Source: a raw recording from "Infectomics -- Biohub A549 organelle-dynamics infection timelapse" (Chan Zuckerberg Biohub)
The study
Live A549 human lung adenocarcinoma cells carrying a fluorescent organelle reporter are imaged in 3D over time on Mantis, a label-free and light-sheet microscope, either uninfected or infected with Zika or dengue virus. With this marker the record lists uninfected fields (wells B1, B4) and dengue fields at MOI 5 (B2, C4).

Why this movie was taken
It is one of 12 uninfected control fields, with no virus or vehicle added, for comparison with infected wells; it was not chosen for any event. Top panel: fluorescence, green = TOMM20 (mitochondria), magenta = mCherry viral infection sensor. From general knowledge, not the record, such sensors sit in the endoplasmic reticulum and move to the nucleus when viral protease cuts them. Bottom panel: label-free phase of the same field, one plane. 50 frames, 28 min apart, from 4.5 to 27.37 h after the plate's other wells were infected (taking the archive's clock as the first frame); 0.189 µm per pixel. Fluorescence is a projection that may miss part of the cells' depth, shown at gamma 0.7 with fixed contrast; bright parts can saturate. Bleaching, drift and focus are uncorrected. Fields of one well may overlap.

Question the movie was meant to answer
Without virus, how do the cells, their mitochondria and the sensor signal look and behave over about 23 h?

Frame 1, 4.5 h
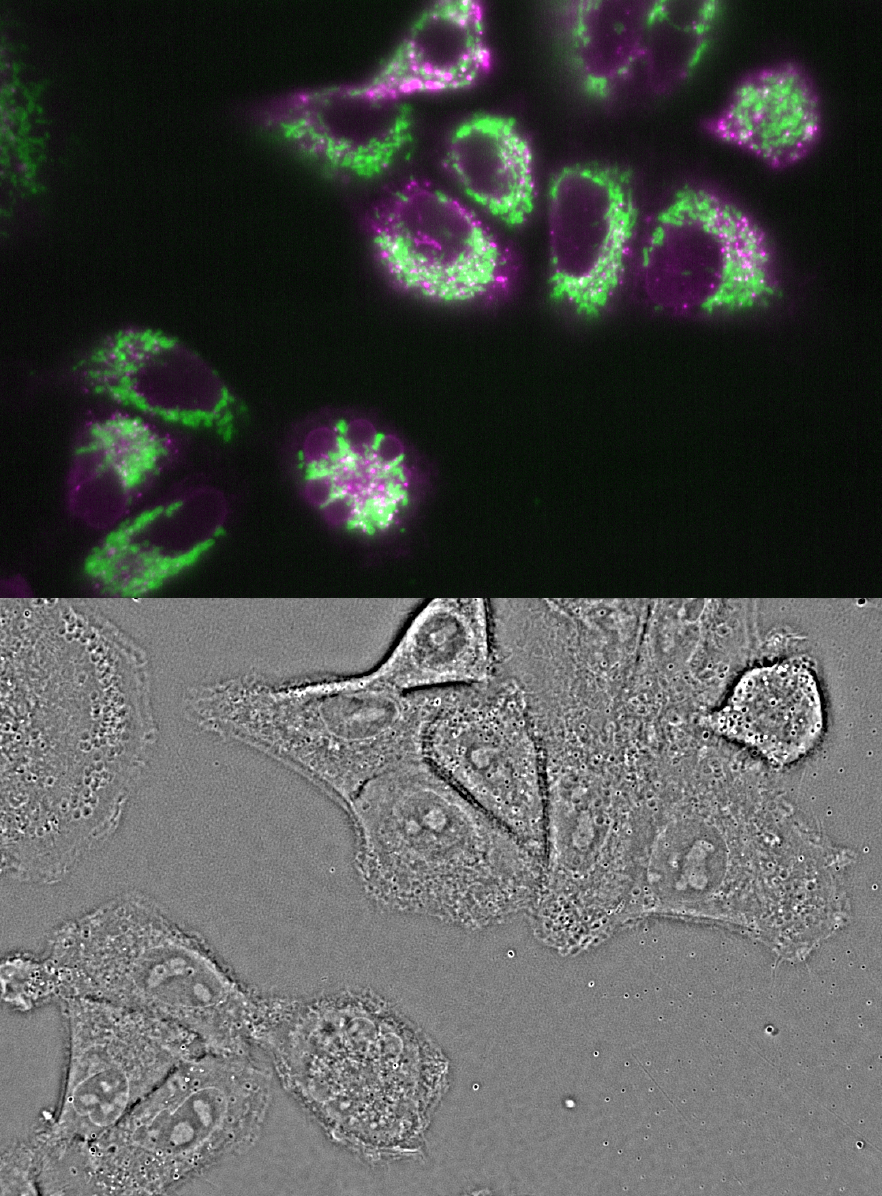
These are A549 lung carcinoma cells, an epithelial line that grows as loose islands, migrates, and in healthy culture usually divides about once a day. TOMM20, a receptor of the outer-membrane import complex, outlines their mitochondria, which move along microtubules and constantly fuse and divide. The mCherry sensor should stay outside the nucleus until a viral protease cuts it; with no virus here, the movie sets the baseline for growth, mitochondrial layout and sensor background.

Most cells are in interphase and well spread, with intact nuclei and prominent nucleoli in phase, and broad space left to grow into. Their mitochondria form dense perinuclear networks of short tubules and grains, often heaped on one side of the nucleus, while the thin outer cytoplasm holds few. The sensor appears mainly as puncta among the mitochondria, perhaps in lysosomes or ER-derived aggregates, with a weak haze over nuclei. That haze exists without protease, so only a clear rise above it would suggest cleavage.

The population is uneven. One cell in the lower island has several rounded nuclear lobes, with mitochondria squeezed between them like spokes, probably after a failed division. Another, at the upper island's edge, is compact and rounded: it may be entering mitosis or poorly attached, which later frames may resolve.

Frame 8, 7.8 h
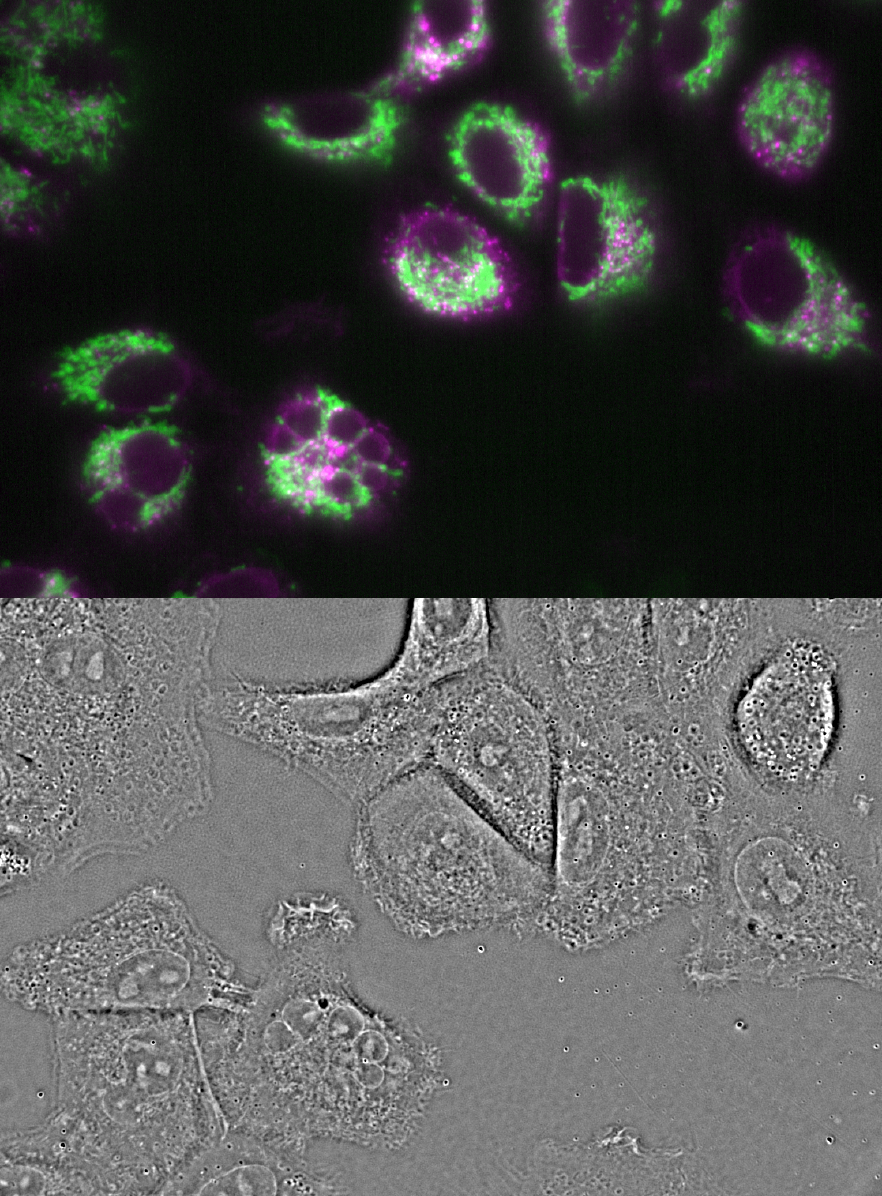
The cells spend this interval migrating and rearranging their interiors, with no division visible. The multinucleated cell flattens, then turns toward the gap between the islands and pushes out a ruffled protrusion by 7.8 h, so it remains motile. Its nuclei now look like separate round bodies, each with its own outline, rather than lobes of one nucleus. Mitochondria line the gaps between them, and sensor puncta gather at the shared centre, probably where microtubules converge and dynein collects organelles.

The compact cell loses its pointed tail and becomes oval but stays rounded for over three hours. A normal mitosis is now unlikely; poor attachment or a mitotic arrest remains possible.

A broad, flat cell advances to meet the upper island's pointed cell, while that island's outermost cell moves into open space with its mitochondria mostly ahead of the nucleus. In the lower island, one cell's mitochondria spread from a one-sided heap to surround its nucleus. Nuclear sensor haze shows no sustained rise.

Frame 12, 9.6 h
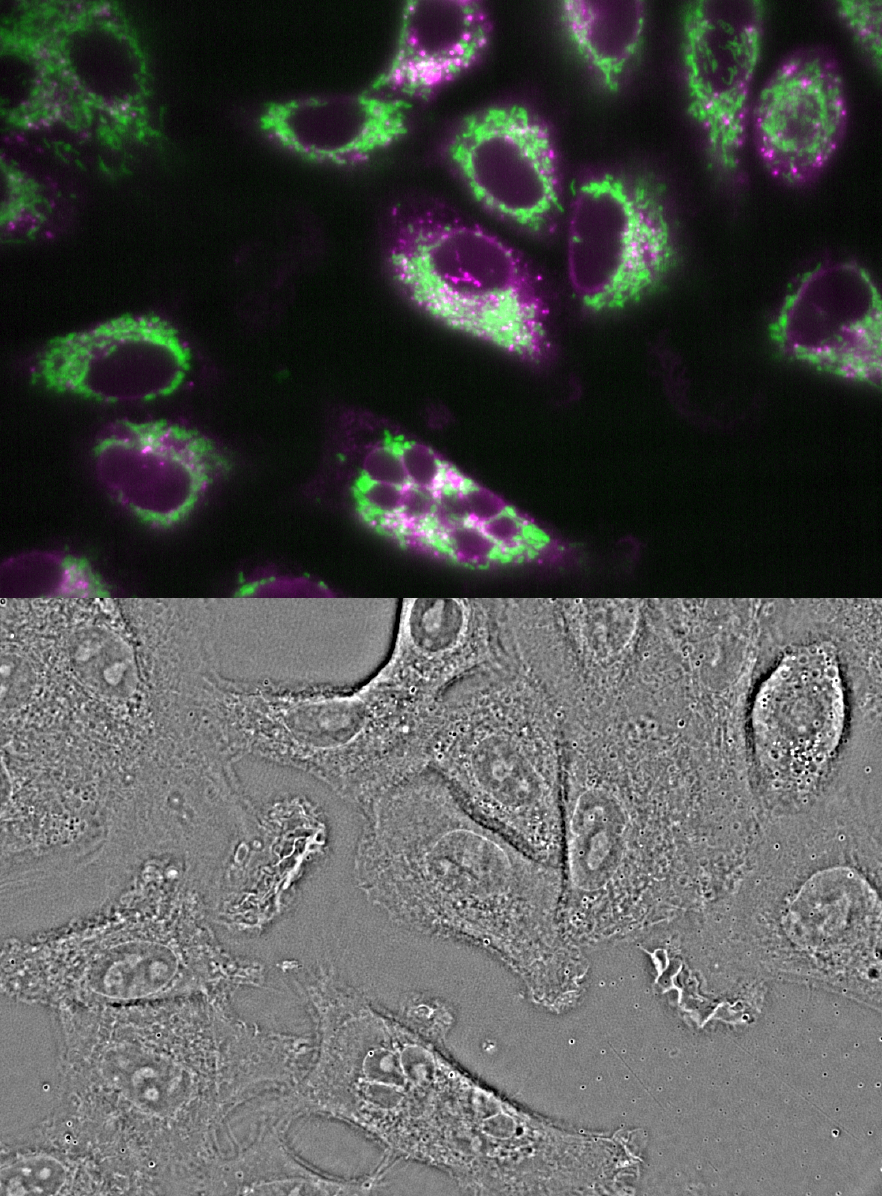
The multinucleated cell repolarizes. Its protrusion into the gap between islands stops ruffling and narrows to a point by 8.2 h, and is drawn in by 8.7 h, when a new ruffled front faces the open space, where the cell then elongates. Its nuclei shift from a rosette into clusters along the new axis, and sensor puncta and mitochondria spread between them, so the single organelle centre has loosened. Actin pushing and microtubule or actomyosin forces probably reshape the interior together.

The broad, flat cell across the gap appears to advance a thin, ruffled lamella into it. In the upper island, the sensor-rich cell pushes a narrow protrusion into free space, with mitochondria packed toward it. Its sensor outlines the nuclear rim and a line across the nucleus, probably an envelope fold. This supports ER residence; the nuclear interior stays dim.

The compact cell remains rounded, but a nucleus-like body is now discernible, encircled by mitochondria, making mitotic arrest less likely. No division is visible.

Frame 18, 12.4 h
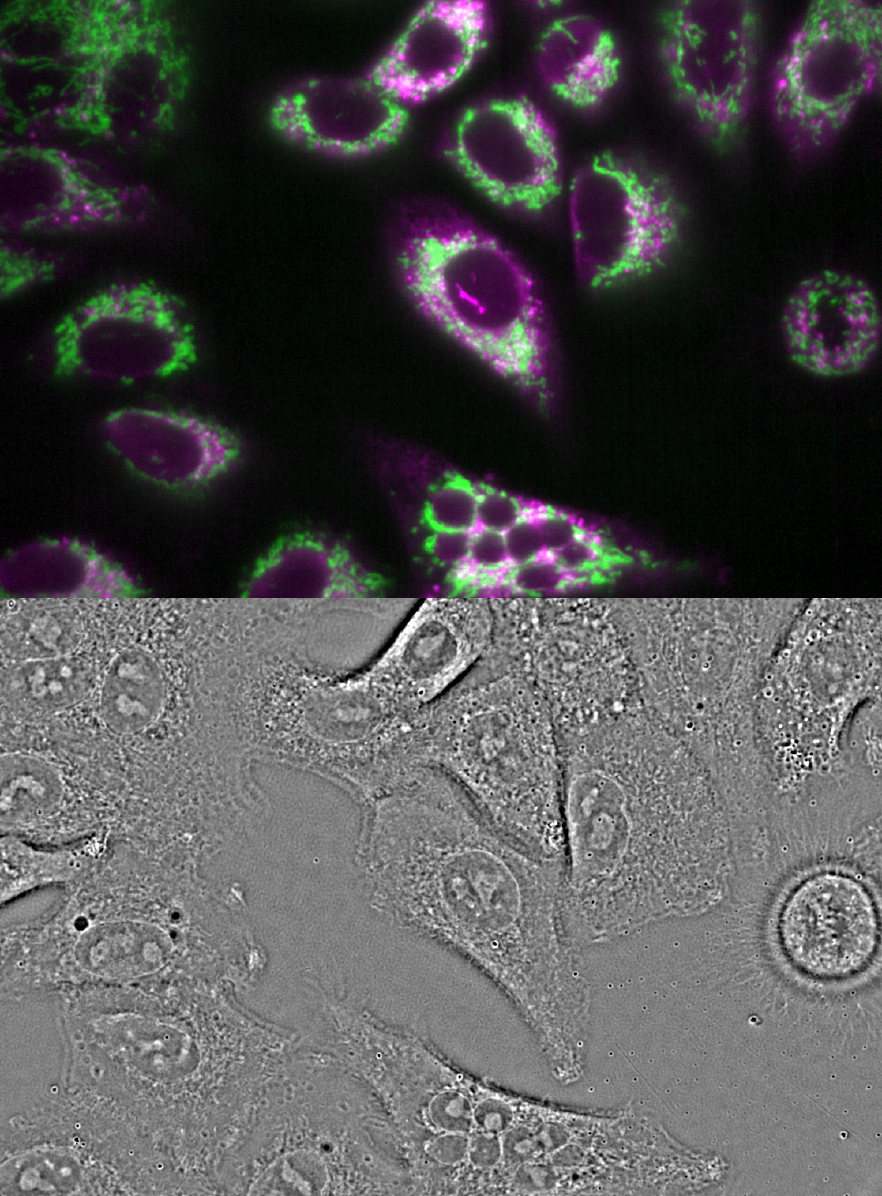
The population now enters division, the first clear mitoses of the movie. A cell at the upper island's edge is round at 11.5 h, ruffled and smaller at 12.0 h, and by 12.4 h flattening again with a small, re-formed nucleus and its mitochondria to one side. It has probably divided, with its sister outside the field. The upper island's outermost cell, the one that had moved into open space, is still spread with an intact nucleus at 12.0 h, then a sphere at 12.4 h. Retraction fibres mark its former footprint, probably keeping it anchored. Its nuclear outline has gone, and its mitochondria are scattered as short pieces around a clear centre, probably occupied by chromosomes and spindle. In other mitotic cells, CDK1 drives rounding and Drp1-dependent mitochondrial fission.

The compact cell spreads after 11.5 h without dividing, so it was an interphase cell, perhaps poorly attached. The sensor-rich cell lengthens its protrusion, and its bright nuclear line thickens and persists, fitting a stable envelope fold rather than sensor release.

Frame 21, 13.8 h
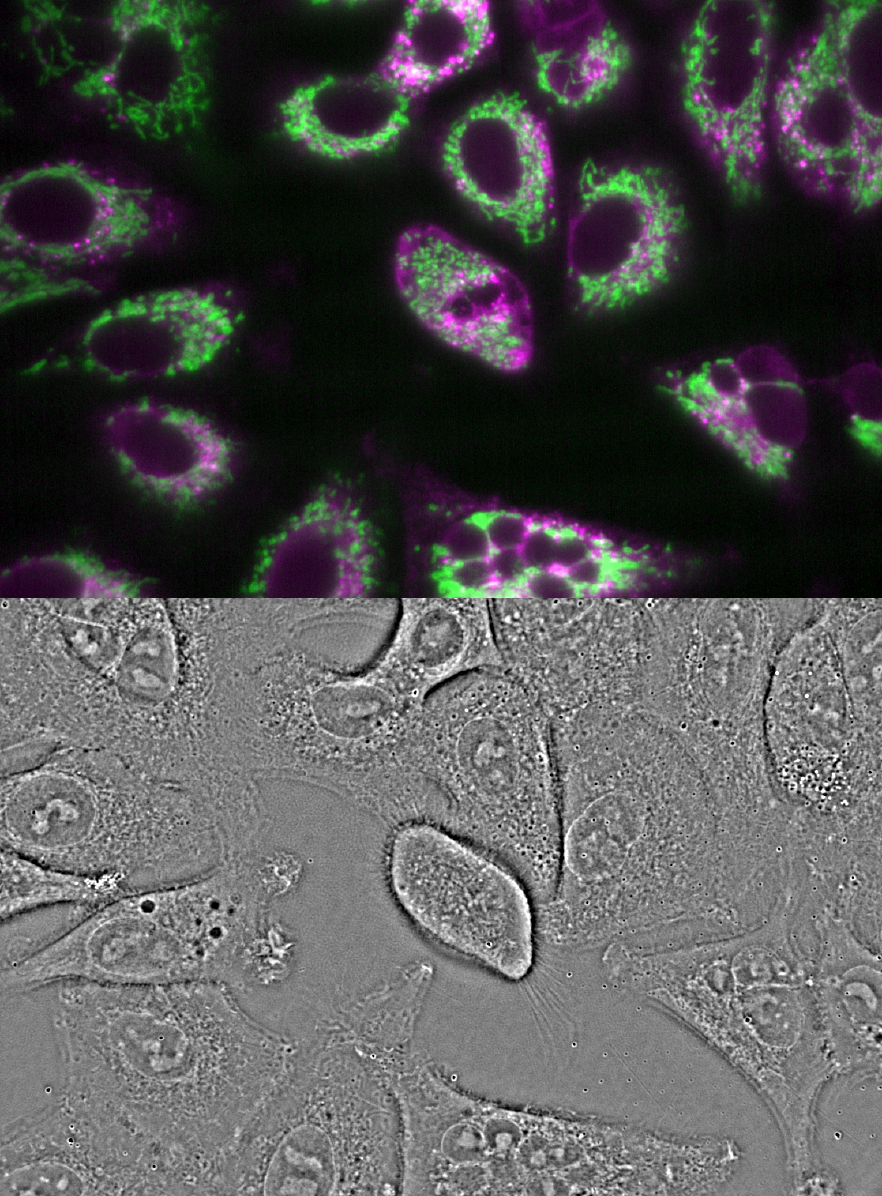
The upper island's outermost cell completes mitosis, but imperfectly. By 12.9 h its sphere has been replaced by two blebbing cells joined by thin strands, so anaphase and cleavage fit within 28 minutes. Both spread by 13.8 h, still linked by a fine strand, probably the intercellular bridge awaiting abscission. The daughter wholly in view has re-formed three unequal nuclear compartments instead of one nucleus, with mitochondria threaded between them. Chromosomes probably lagged or segregated unevenly and gained separate envelopes; such errors are common in cancer lines, and may be how the multinucleated cell arose.

The sensor-rich cell enters mitosis next. At 13.4 h it is spread with an intact nucleus; by 13.8 h it has contracted into a thick lens, trailing retraction fibres, and its nuclear outline is gone. Its mitochondria are now scattered grains, and sensor-marked membrane surrounds dark central patches, probably chromosomes. The bright nuclear line disappears with the envelope, supporting the fold interpretation. The sensor redistribution here reflects mitosis, not viral protease.

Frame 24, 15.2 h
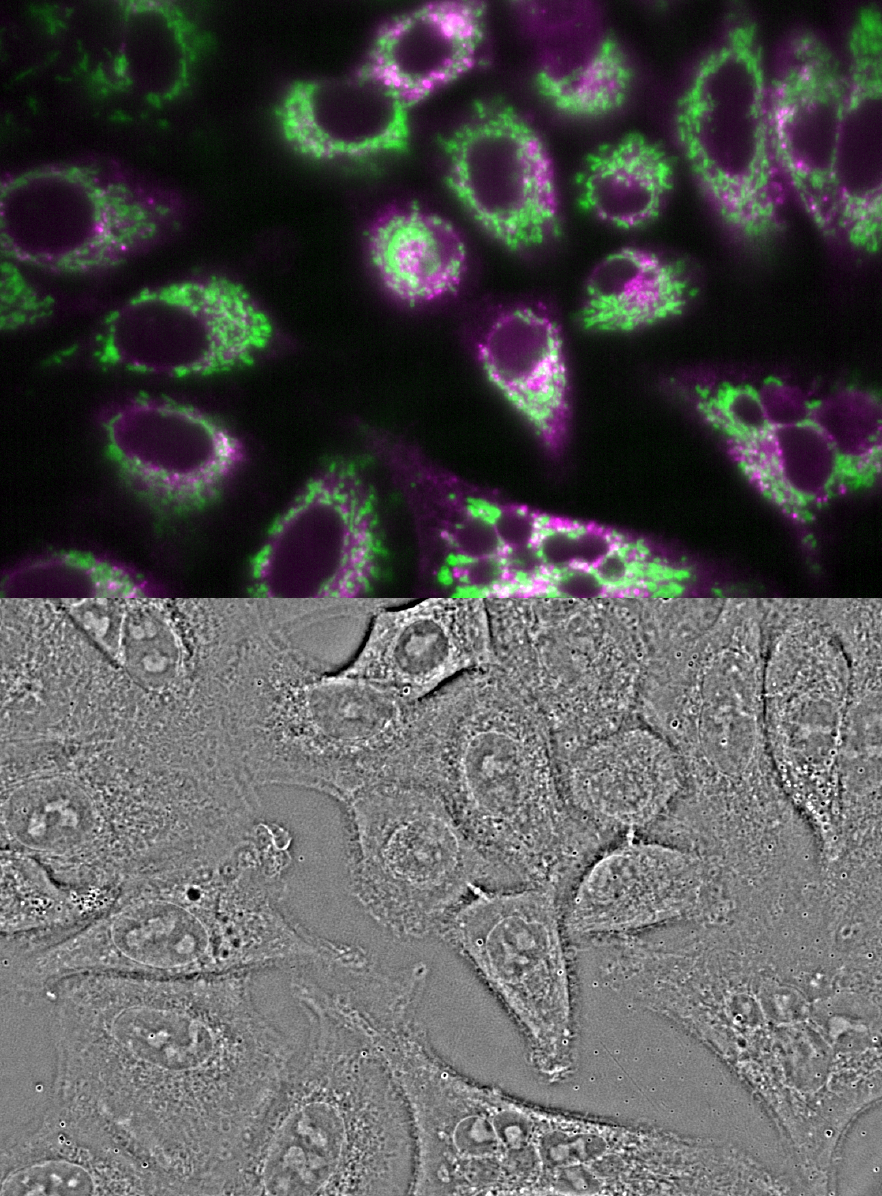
Two neighbouring cells divide within about an hour of each other, and each pair of daughters inherits mitochondria and sensor-marked membrane. The sensor-rich cell is two spheres with granular mitochondria at 14.3 h. Its daughters have rounded nuclei by 14.8 h and spread by 15.2 h, still joined by a bright knot, probably the midbody. The lower daughter extends a pointed, ruffled protrusion away from its sister, with mitochondria gathered behind it.

The flat cell beside it is faster still. Its nucleus is intact at 14.3 h, but at 14.8 h it is a sphere ringed by retraction fibres, with organelles excluded from a central bar, probably the metaphase plate. By 15.2 h daughters lie on either side of that plane, with nuclei re-formed, fitting chromosome separation perpendicular to the plate. Nuclear sensor haze stays weak in the clearest daughters, as expected without protease.

The earlier daughter keeps its separate nuclear compartments, so they are not just a brief telophase stage. Its sister now lies against it with no clear boundary; failed abscission is possible, but so is simple contact.

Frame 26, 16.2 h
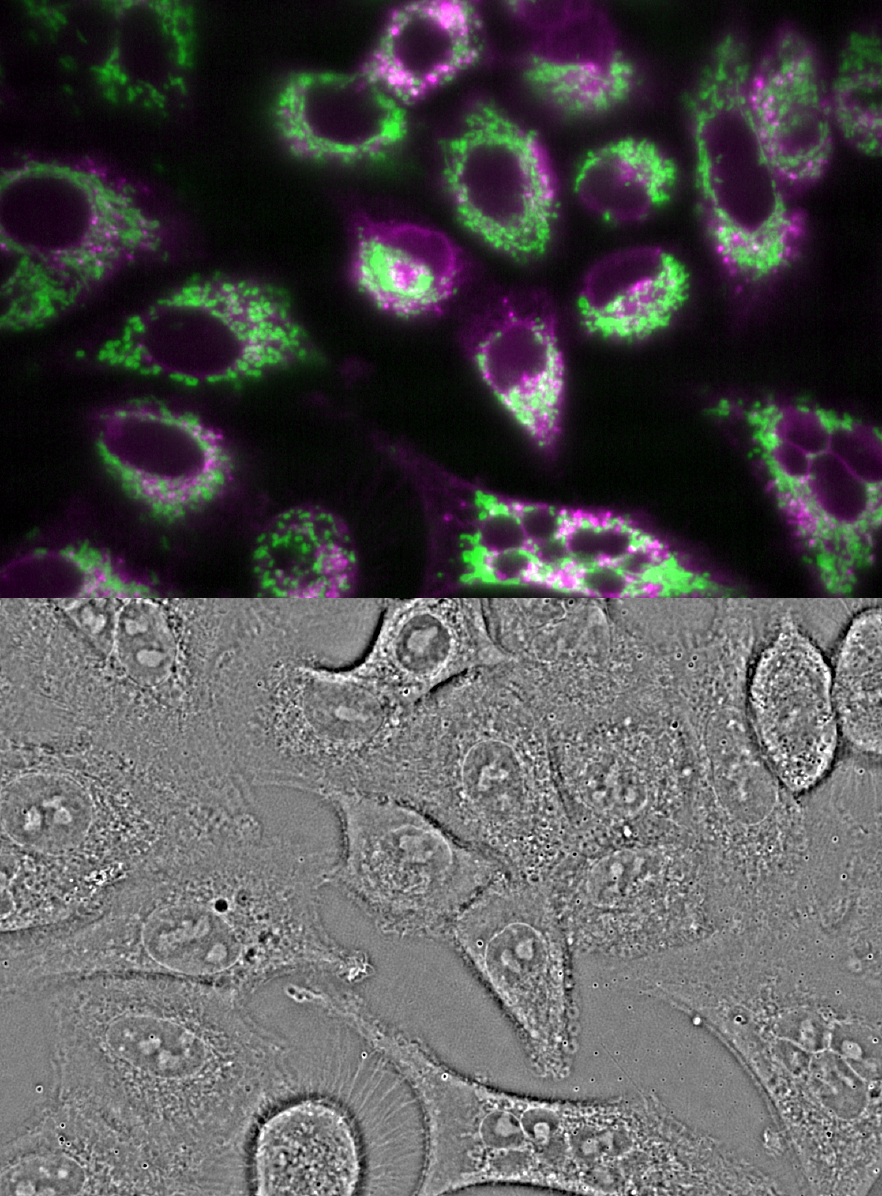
The four recent daughters pass from mitotic exit into early interphase. Their nuclei enlarge and nucleoli become distinct, probably as nuclear import and ribosomal RNA synthesis resume. Mitochondria that encircled the young nuclei gather into one-sided caps, perhaps as microtubules refocus at the centrosome. Both bright intercellular bridges persist at 15.7 h but are no longer evident at 16.2 h. This suits abscission, though a bridge could be hidden by spreading cells. Several daughter nuclei carry a modest sensor haze, perhaps from mixing during open mitosis or overlying ER; it needs no viral protease.

The abnormal division instead appears to be undone. The sister's nucleus now packs into the same cluster as the three compartments, with one mitochondrial pool beneath them all and no cell border between, so the furrow has probably regressed and made one multinucleated cell. In other human cells, missegregated chromatin left in the bridge can cause such regression [PMC8699595].

Beside the large multinucleated cell, another flat cell enters mitosis: intact at 15.7 h, it is by 16.2 h a sphere with radial retraction fibres and granular mitochondria. So does a cell at the field edge by the upper island. Its neighbour, the once-compact granular cell, contracts into a lens as the sphere forms but keeps a nucleus-like clearing.

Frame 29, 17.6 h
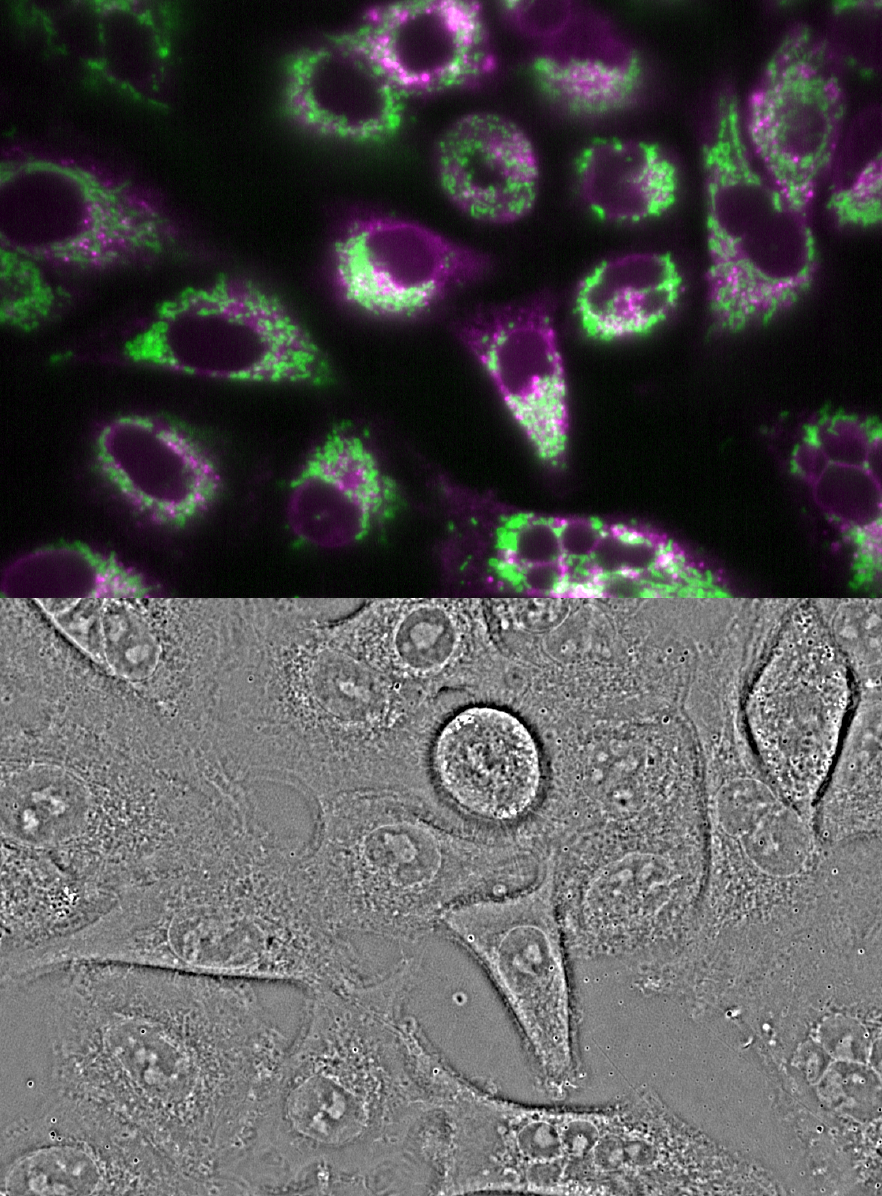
Divisions continue, mostly one cell at a time. The sphere beside the large multinucleated cell narrows by 16.6 h, apparently during cleavage, with its probable sister at the field edge. By 17.1 h it has flattened into its old footprint with a single re-formed nucleus, and its mitochondria sit in a one-sided cap. The sphere at the field edge by the upper island divides as quickly: by 16.6 h two daughters lie on its old site with nuclei re-forming and a bright knot between them, probably the midbody. A central flat cell of the upper island keeps its nucleus and tubular mitochondria until 17.1 h, then is a sphere at 17.6 h, its mitochondria now short grains around a dark core, probably chromosomes. Fragmentation and rounding thus come together within 28 minutes.

The once-compact cell stays lens-shaped for over an hour with a nucleus-like clearing and does not divide; losing its hold on the rounding neighbour perhaps let it contract.

The lower sensor-rich daughter packs mitochondria into its pointed end, perhaps supplying ATP locally. The nuclei left by the abnormal division stay clustered but separate. Sensor haze in the recent daughters' nuclei persists without rising, fitting a protease-free background.

